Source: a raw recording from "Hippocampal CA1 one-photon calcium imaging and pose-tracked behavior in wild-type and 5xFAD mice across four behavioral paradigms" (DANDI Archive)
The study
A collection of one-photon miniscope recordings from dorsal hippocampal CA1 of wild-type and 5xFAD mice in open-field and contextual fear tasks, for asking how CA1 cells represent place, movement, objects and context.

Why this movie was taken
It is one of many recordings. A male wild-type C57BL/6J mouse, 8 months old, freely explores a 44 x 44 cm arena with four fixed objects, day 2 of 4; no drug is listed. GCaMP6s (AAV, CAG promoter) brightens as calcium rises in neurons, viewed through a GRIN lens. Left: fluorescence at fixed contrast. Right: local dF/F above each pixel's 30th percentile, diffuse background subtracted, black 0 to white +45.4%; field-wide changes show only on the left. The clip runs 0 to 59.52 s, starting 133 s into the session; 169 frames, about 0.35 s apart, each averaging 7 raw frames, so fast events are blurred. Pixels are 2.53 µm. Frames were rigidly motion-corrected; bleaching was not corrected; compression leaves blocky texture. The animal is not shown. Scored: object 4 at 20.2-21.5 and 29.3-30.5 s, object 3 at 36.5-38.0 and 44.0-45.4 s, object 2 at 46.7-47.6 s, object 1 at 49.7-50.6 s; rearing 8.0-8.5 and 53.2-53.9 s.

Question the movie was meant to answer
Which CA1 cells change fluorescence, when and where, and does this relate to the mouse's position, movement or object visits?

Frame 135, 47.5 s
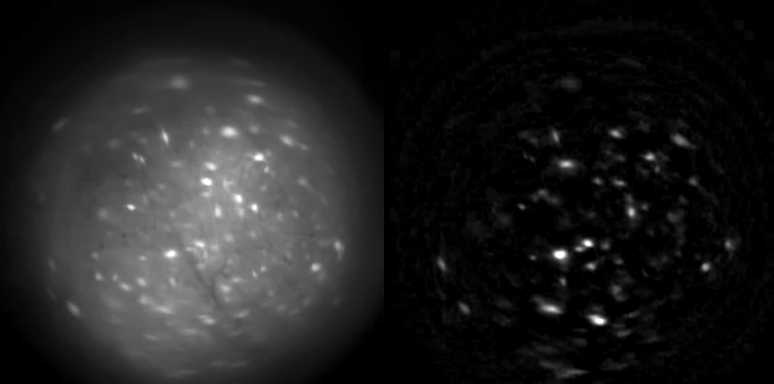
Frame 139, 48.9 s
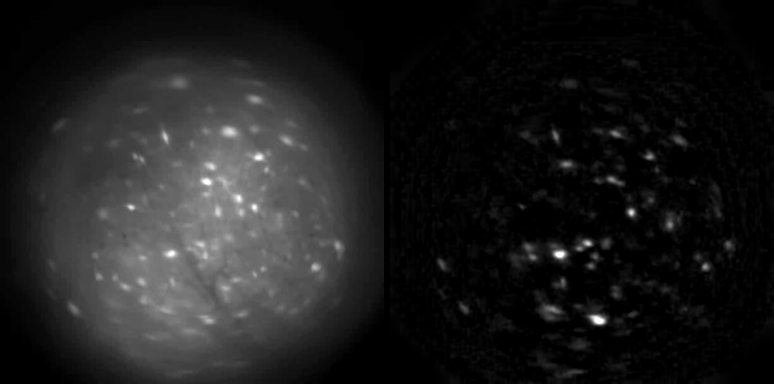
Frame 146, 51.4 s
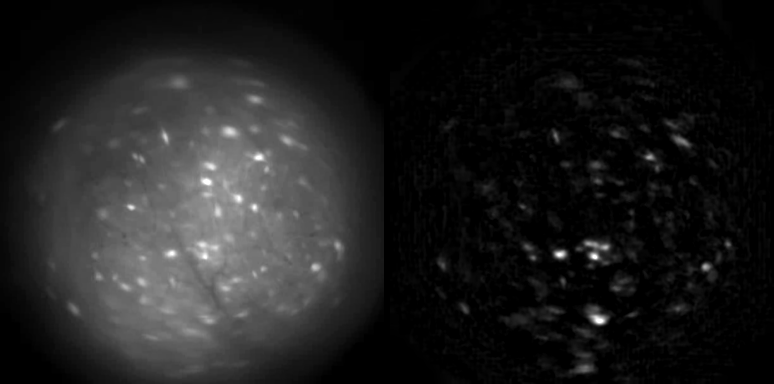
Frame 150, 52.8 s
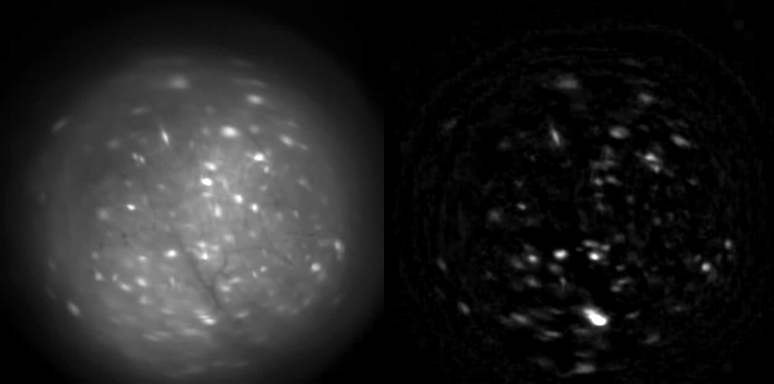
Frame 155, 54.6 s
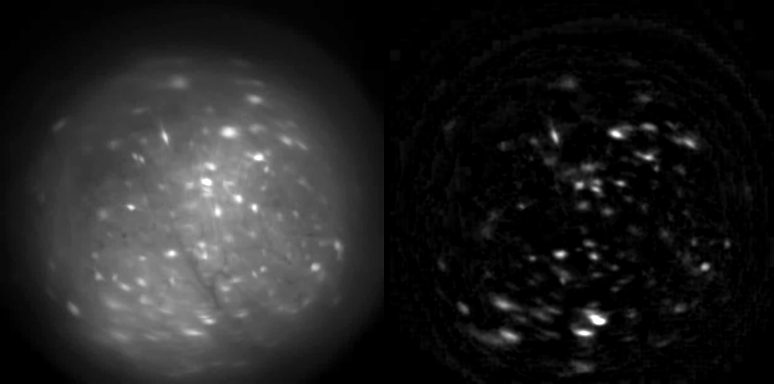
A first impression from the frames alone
One neuron's calcium ratchets upward through repeated bursts, each peak higher than the last. Seen: from 46 s it peaks near 55% (48.2 s), 78% (52.8 s) and 93% (58.8 s) above baseline, falling only partway between peaks. The saturated dF/F display hides most of this climb. Its position matches the lower pair member at 31.9 s. It fires across wall, centre and corner, so a single coarse place does not explain it. Established: CA1 cells can abruptly gain strong firing after dendritic plateau potentials. Inference: the escalation could be such a change in drive, summation of bursts on slow clearance, rising excitability, or the mouse staying near one field. A flank source merges at 52 s and may inflate that step.

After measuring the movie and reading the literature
Staircase calcium rise is mostly stacked bursts
One hippocampal neuron's calcium signal climbs in ever-higher peaks over about 14 seconds, but its jumps are similar in height and land on signal left over from earlier ones, so the climb by itself does not show that the bursts are growing.

What could not be tested comes first. There are no spikes, no coordinates and no footage beyond the clip, and the local demixing was unstable. So cause is inferred, for one cell in one movie.

The climb itself is seen. A neuron near the dark vessel is silent until 31 s, fires with a brighter neighbour at 32 s, then from 45.7 s reaches peaks near 63%, 96% and 114% above baseline, with troughs rising from 12% to 49% to 66%. The left image is unclipped, and the rise survives without background subtraction. Seven-frame averaging and compression blur fast spikes but cannot plausibly create steps lasting seconds in one cell; they do prevent resolving the spikes inside each burst. The 59.5-s excerpt cuts off the last peak and hides what follows. The cell has the largest range of 269 ROIs, so it was noticed for being extreme.

Does each burst grow? The jumps are 47.7, 54.0, 49.0 and 51.0 units, and 47-58 across background choices. The floor rises instead. For the three late events, identical bursts on a 10-s decay explain nearly as much as free ones, R2 0.982 against 0.987. Summation on slow decay is therefore the leading account, at about 75%.

Several measurements go against a pure version. Over all four events free sizes fit better, 0.978 against 0.930, as 46, 69, 63, 75. A 6-s decay gives late bursts growing 80, 88, 99, with a poorer fit. The slope at 52 s is steepest, though a flank source joins there. Strong removal of the inner flank makes the last jump 48% larger than the one before, without a steady rise. Its decay, 12.1 s, is slow for this movie, where 15% of segments reach 8 s; firing continuing between bursts could look the same.

The outer flank does not drive the climb: it adds strongly at 52 s and not at 57 s, where the core rises as much.

Rising runs occur in 58 of 944 ROIs in five other movies and 19 of 269 here; descending runs are more numerous overall, 125 to 77. Near-equal jumps occur in only 7 of 77 such ROIs and strictly growing ones in 16, so I do not claim summation explains the class.

Place-field plasticity has no positive support. That slow GCaMP blends earlier and new activity is known from paired spike recordings in PMC7518847. What remains is one more example cell.

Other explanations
1) Burst drive grows as well: open, about 20% as an important contributor. The last fitted burst is 58-74% above the 32-s one and 14-24% above the one before, for tau 6-15 s; but the order is 46, 69, 63, 75 at 10 s, and the 32-s event overlaps a bright neighbour. 2) Sustained firing between bursts raises the floor: untested; the slow, atypical decay fits it. 3) Plateau-driven plasticity making a place field: about 3%. Needs position, whole session and voltage or spikes, none available. The scored zones span centre, wall and corner; BTSP-like formation events in the opened paper are largest first, weaker later, but that is lap-based. 4) Flank or background: not the main cause. Outer-flank leak 0.04 leaves 47, 54, 47, 51; it adds 32.6 units at 52 s but 0.8 at 57 s, where the core rises 47. Inner flank co-varies and may be the same cell. 5) Motion or clipping: unlikely (caption shift <=0.9 px). 6) Staying near one field: not testable. 7) Selection: this ROI ranks 1 of 269 in range.

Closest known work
Nearest: PMC7518847 (opened in passages), spikes and GCaMP6 in cortex: slow decay blends earlier and new activity into delayed, gradual signals, and decay varies between cells. Same: slow GCaMP6s integration. Differs: cortex, two-photon, spike ground truth. PMC8775446 (opened in passages): CA1 miniscope, fitted events are subtracted so later overlapping ones can be scored. PMC12483510 (opened in passages): CA1 place-field formation in head-fixed mice; large transients often form no field. PMC5138832 (opened in passages): slow high-affinity GCaMPs distort transients. Left as new: only one further example cell; no new principle.

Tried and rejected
Local NMF (a check crashed) was unstable and not used for burst sizes. Late jumps at the core: 48.3, 62.7, 47.8 (5 parts), 60.2, 58.1, 53.8 (6 parts), and 0, 69.0, 13.8 (8 parts, where the cell was split); no version grows throughout. In 5 and 8 parts the 32-s event is assigned to a part shared with the upper cell, so its membership is not settled. CNMF-E was not run. A far-side ROI gave jumps 18.3, 20.2, 20.7, 19.6, with erratic decay fits (5.9, 81.1, 11.1 s). Deconvolved sums grow more at short tau: 54, 79, 82, 101 at 6 s; 48, 68, 64, 79 at 10 s. In the band-passed trace, jumps of the run scored (last three or earlier peaks) were 43.5, 35.6, 42.7. My first draft called the whole staircase class summation and gave 85%; the 7 of 77 count and atypical decay removed that generalisation.

